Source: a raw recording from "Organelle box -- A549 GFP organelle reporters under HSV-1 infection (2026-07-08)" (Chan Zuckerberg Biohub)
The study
The archive films live A549 human lung adenocarcinoma cells, each well carrying one GFP-tagged organelle marker, either uninfected or given mCherry-tagged herpes simplex virus 1 (HSV-1) at MOI 3.

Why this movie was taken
It is one field of many in an organelle-by-infection collection, not chosen for what it shows. This field is from well C1, with virus; for this marker there are 32 fields with virus (wells B1, C1) and 18 uninfected control fields (A1, D1). Top left: GFP-SEC61B, endoplasmic reticulum marker, maximum projection that may not span the full cell depth. Top right: label-free phase, one plane. Bottom left: the virus's mCherry, which fills infected cells, one plane. Bottom right: Hoechst (DNA), one plane. Spinning-disk confocal, 0.351 µm per pixel. Seven frames, at 0, 3, 6, 9, 12, 15 and 18 h after virus addition; cells can move, divide or detach unseen between frames. Contrast is fixed, fluorescence is shown with gamma 0.7, and the brightest parts can saturate. No correction for bleaching, drift or focus was added.

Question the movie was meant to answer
Over 18 h after virus addition, do the ER marker, cell shape, viral mCherry and nuclear DNA stain change, and if so when and in which cells?

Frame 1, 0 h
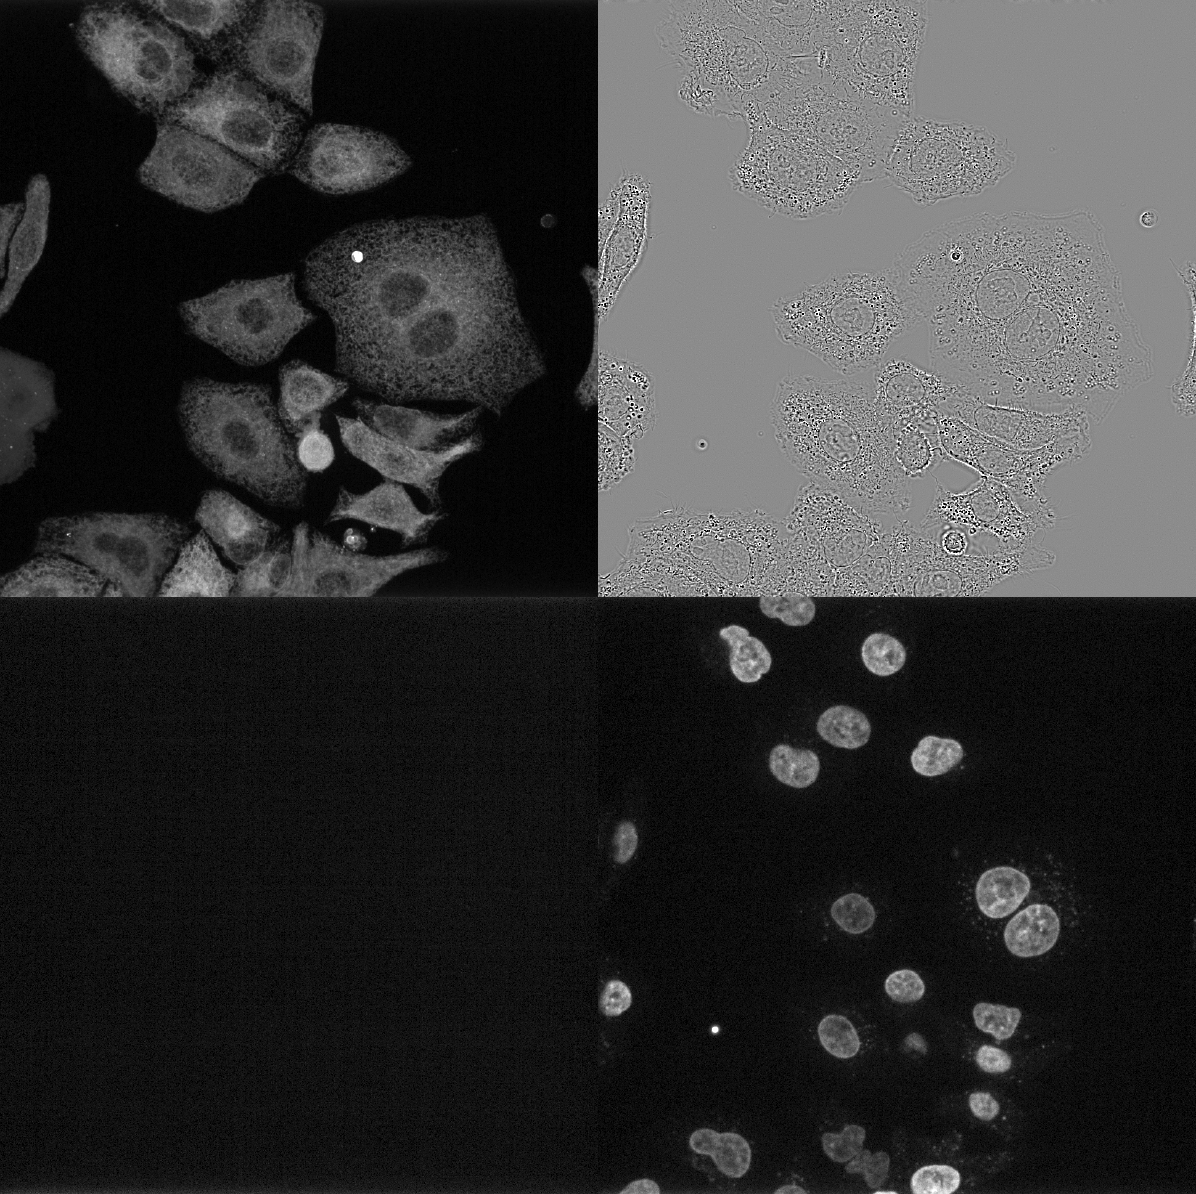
These A549 lung carcinoma cells are at the start of exposure to HSV-1 and still look uninfected. No cell shows viral mCherry above background, as expected before incoming genomes have been expressed, so the frame cannot tell which cells have taken up virus. SEC61B, a subunit of the translocon that feeds new secretory and membrane proteins into the ER, marks a network that is dense around the nucleus and thins into a fine mesh in the flat cell margins. Nuclei stand out as dark ovals within it.

From other work, HSV-1 delivers its DNA through nuclear pores, replicates it in compartments that push chromatin aside, makes its glycoproteins at the ER, and buds capsids through the nuclear envelope, which is continuous with the ER. The experiment therefore asks how the ER, the nucleus and cell shape change as viral expression rises.

For now most cells are spread and adherent, with granular cytoplasm and textured Hoechst-stained chromatin. The population is already uneven: one very large cell has two nuclei, several nuclei are lobed, and ER-marker levels vary. One compact, bright cell among the smaller cells is rounded, either in division or poorly attached. This early, rounding is unlikely to be viral, so later rounding needs comparison with this baseline.

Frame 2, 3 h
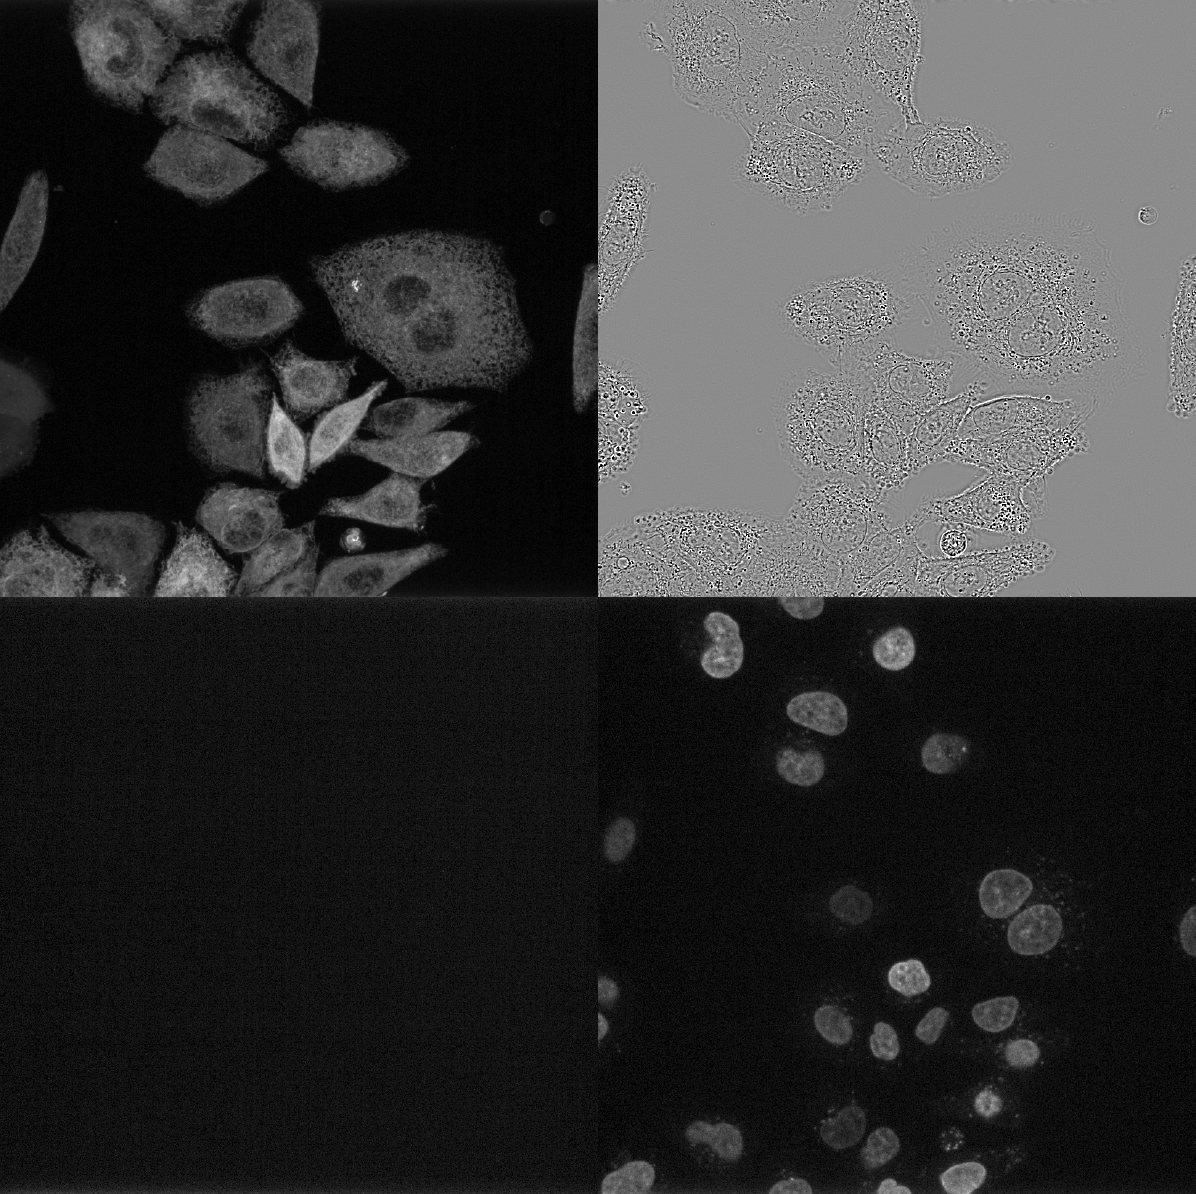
The rounded, SEC61B-bright cell has almost certainly divided: two slender, equally bright cells with small nuclei now lie where it was. That settles the earlier doubt in favour of mitosis, and the matching SEC61B levels fit daughters inheriting the mother's ER and its marker.

No cell yet shows viral mCherry. In other work HSV-1 immediate-early genes are already active by 3 h, so infection may be under way while the reporter is still too scarce or immature to detect.

Several cells have drawn in their ER-filled margins. The angular cell beside the binucleate giant is now a compact ellipse, and in some cells the nuclear shadow has faded, probably because thicker cytoplasm now overlies the nucleus in the projection. Early viral effects or ordinary shape change could both do this.

Hoechst is weaker in many nuclei, most clearly in that compact cell, but not in all. Bleaching or a focal shift could contribute, so this is not yet evidence of viral chromatin remodelling.

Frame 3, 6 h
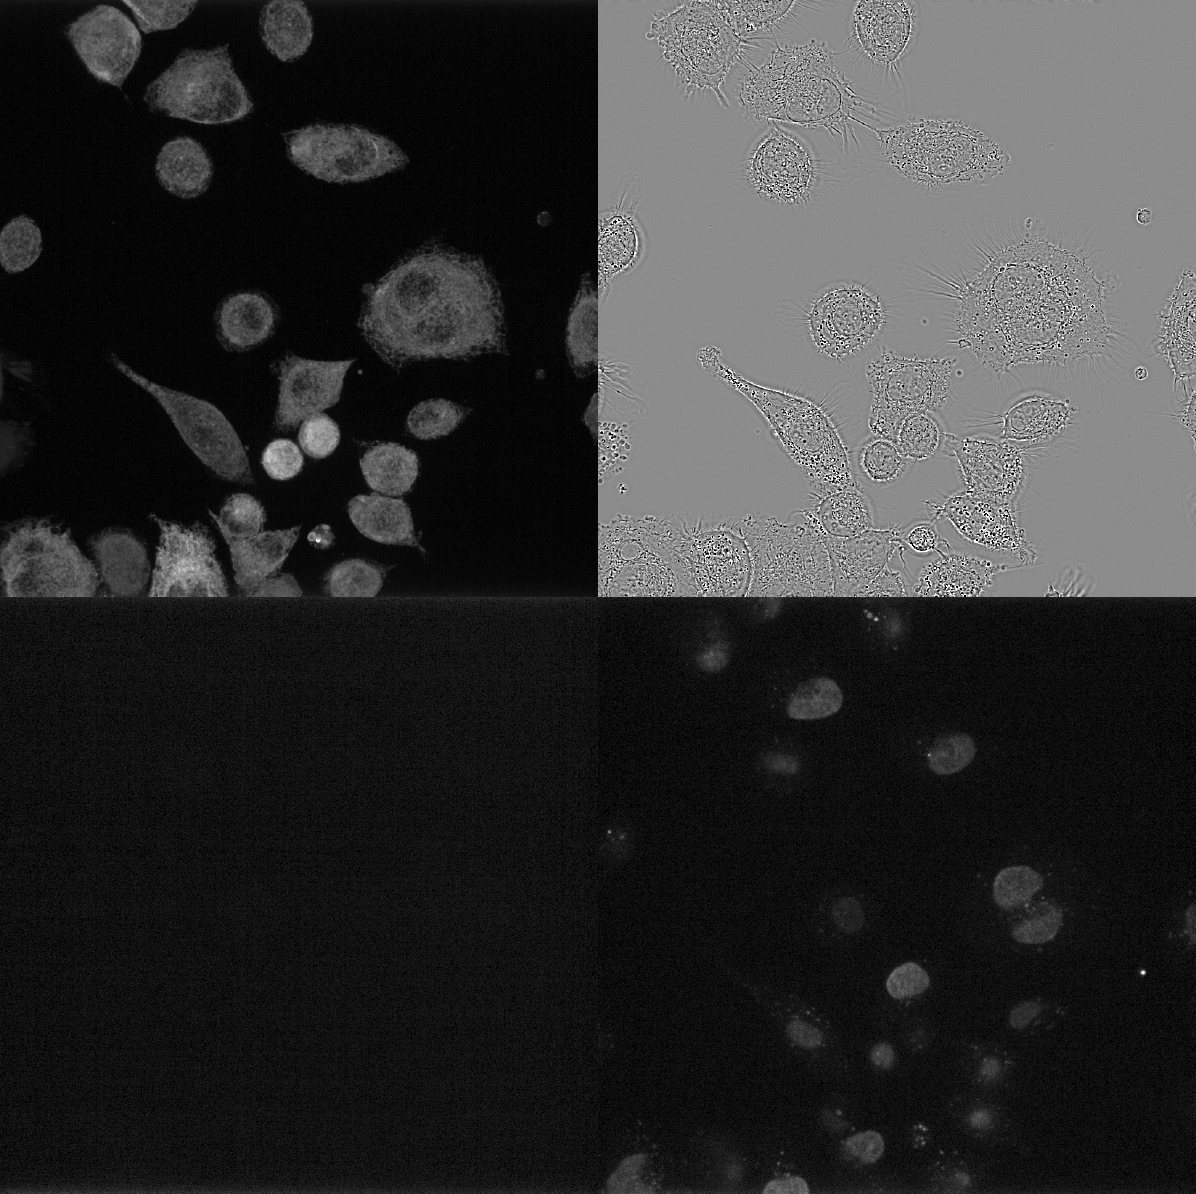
Most cells are now letting go of the substrate and contracting, so the retraction that began in a few cells at 3 h has become population-wide. SEC61B-filled cells covered about 40% of the field at 3 h and cover 26% now, whereas cells in uninfected wells stay spread and cover more of the dish over the same hours. Imaging or culture stress alone therefore does not explain it; adding virus probably does, though no mock or inactivated inoculum is available. The compact ellipse beside the binucleate giant is now a disc, both daughters are spheres, and the giant has pulled in its margins. Thin fibres around many cells in phase are probably retraction fibres, left where adhesions hold while the cell body withdraws. One cell is instead drawn into a long tail, and several at the lower edge remain spread.

Viral mCherry is still undetectable, so shape probably reports exposure or infection before the reporter does. In other work HSV-1-infected cells lose shape and attachment as focal adhesions fail, faster without the viral pUL7-pUL51 complex (PMC5215335), but nothing here shows which step acts.

SEC61B signal persists, packed into smaller footprints. Many rounded cells have blurred, dim Hoechst, probably because their nuclei rose out of the plane. The giant's nuclei, still sharply outlined, have lost about two thirds of their Hoechst since 0 h, against roughly 7 to 22% for typical nuclei in uninfected wells, so bleaching is a minor part; a focal shift or early chromatin change remains possible.

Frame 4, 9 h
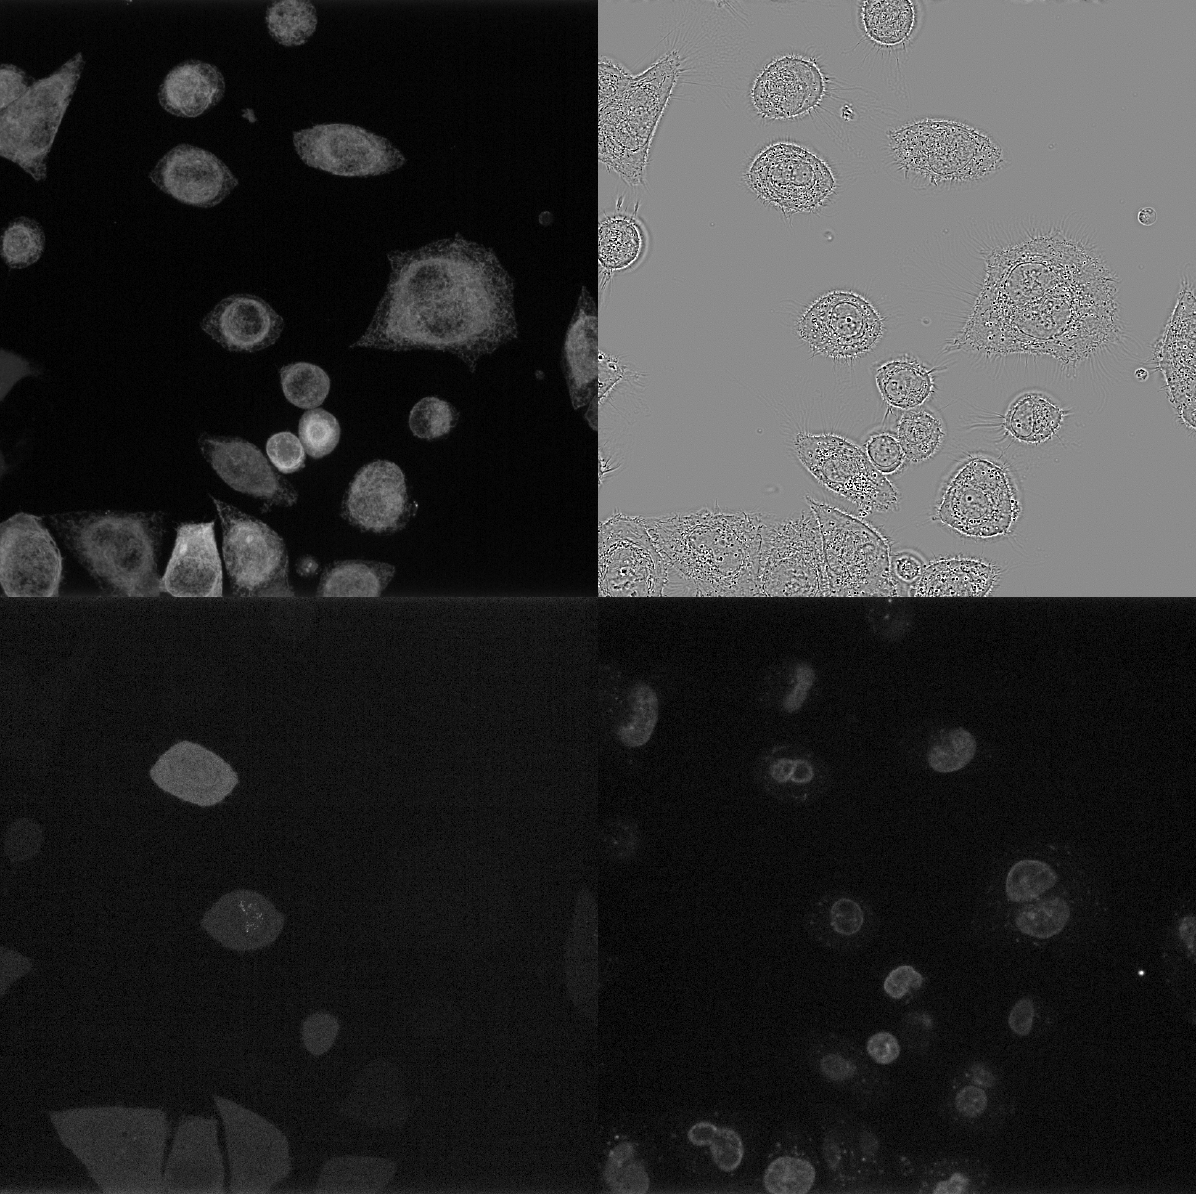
Viral gene expression has now crossed the detection threshold, but unevenly: a little under half of the cell-covered area is mCherry-positive. Viral mCherry fills the formerly round cell near the top most strongly, the disc beside the binucleate giant more weakly, and several spread cells at the lower edge faintly. The giant and its lens-shaped neighbour remain near background. Of the two sisters, only the larger is clearly positive, so their infections probably differ in timing or dose.

Nuclei are remodelling: Hoechst is pushed to a thin rim in the disc, outlines two hollow lobes in the brightest cell, and edges a bilobed nucleus in a faint lower-edge cell. Expanding replication compartments probably displaced the chromatin; bleaching alone would not do this. The disc's mCherry specks overlie its nucleus, but their identity is unclear. SEC61B forms a sharp ring around its nucleus, but the mCherry-negative smaller sister has one too, so compact cell shape may be enough.

Two pairs of cells that were separate at 6 h, one at the lower edge and one at the lower right, now each share a single SEC61B and mCherry outline over two nuclear profiles. They have probably fused, although one cell lying over another is not excluded.

The 6 h rounding was not one-way: both brightest cells have partly respread, while an mCherry-negative cell above the sisters has rounded. The long-tailed cell has retracted its tail.

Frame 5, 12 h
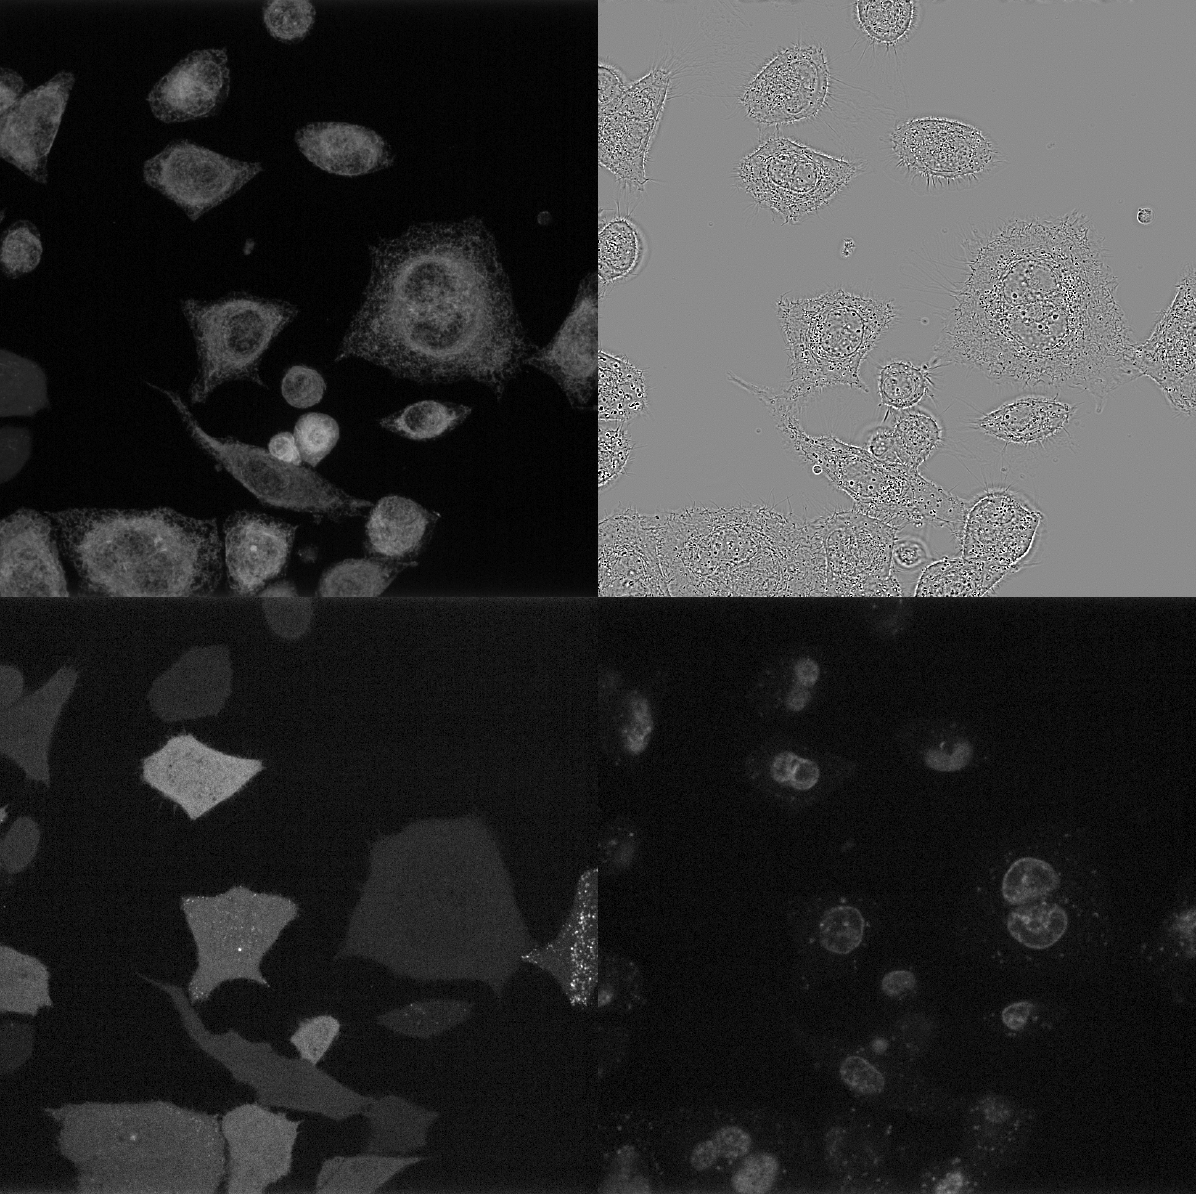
Viral expression has spread to most cells, about nine tenths of the cell-covered area, and risen where it began. The giant, top-edge cell and long-tailed cell are now mCherry-positive, while the lens-shaped cell, the round cell above the sisters and the smaller sister remain near background. This stagger fits unequal dose or timing, and secondary spread is possible.

Chromatin is now marginated in the giant too, with bright rims and internal clumps in both nuclei although its mCherry is faint. Replication compartments probably expand there before much reporter accumulates.

Infected cells are still not simply rounding: the former disc has become angular and nearly doubled its footprint, the long-tailed cell has stretched out again, and SEC61B forms an open mesh in the giant's widened margins. The former disc's mCherry specks now lie through its cytoplasm and at its tips, and the right-edge cell is full of them. Virus particles or vesicles could both explain this.

At the lower edge, two more neighbours have almost certainly fused. Their border is gone and mCherry is continuous. At 9 h one was more than twice as bright in SEC61B as the other; now the level is intermediate and nearly even across the shared outline, which overlap would not produce. One partner's long-standing bilobed nucleus and the other's round one have moved from about 27 to 15 µm apart. HSV-1 glycoproteins can drive such fusion.

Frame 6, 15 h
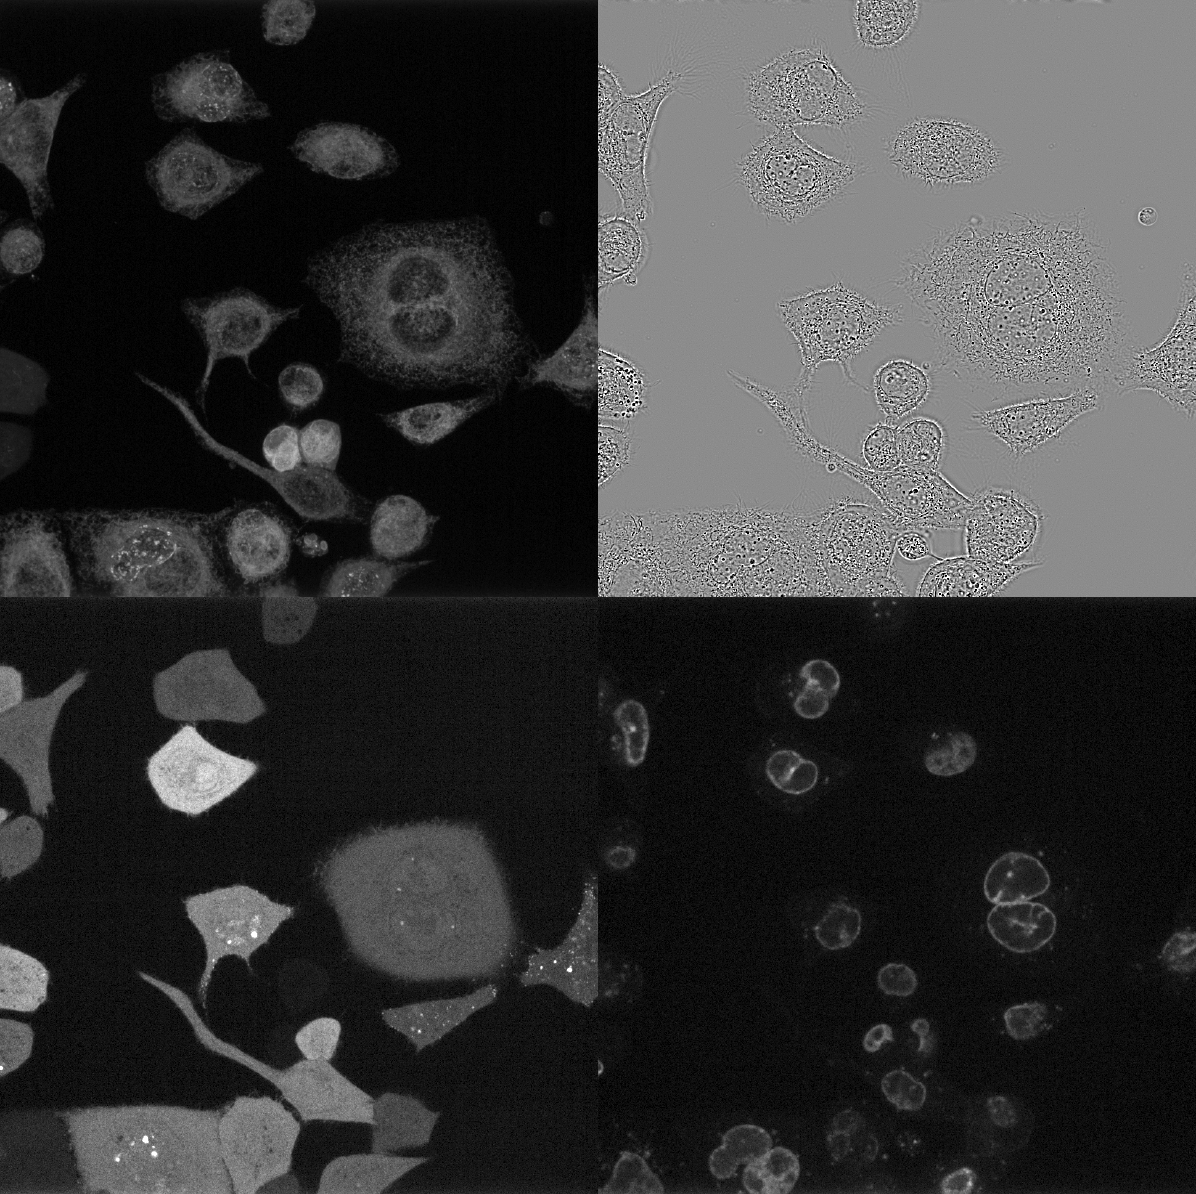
Infection is reaching its late nuclear stage in many cells. Viral mCherry has risen in most positive cells, and the giant's two nuclei have swollen to about 700 µm² in combined profile, a third more than at 12 h and above their size at 0 h, with Hoechst reduced to thin rims around nearly empty interiors with a few clumps. In infected Vero cells too, nuclei enlarge late as replication compartments fill them (PMC6832731); here flattening could contribute. The top pair of cells, a left-edge cell and both sisters have similarly hollow, often lobed or crescent nuclei, although the smaller sister's mCherry barely exceeds background. Expanding replication compartments probably displaced the chromatin. Better focus may sharpen the rims, but the mCherry-negative lens-shaped cell above the giant keeps textured chromatin, as do nuclei in uninfected wells, tying the hollowing to infection.

SEC61B now gathers into bright spots over some nuclei, most strikingly the bilobed nucleus of the fused cell, then the cell above the strongest expresser, and faintly the strongest expresser itself. The fused cell's second nucleus has none although it shares the cytoplasm, so the change seems to form nucleus by nucleus. Nuclear-envelope folding or thickening during capsid egress could explain this; marker aggregation confined to one nucleus is less likely but not excluded. The projection cannot place the spots inside or outside the nucleus.

In the former disc and the fused cell, mCherry forms larger bodies near nuclei, perhaps assembly sites or degradative vesicles. The former disc is withdrawing, leaving thin tails, while the giant spreads further.

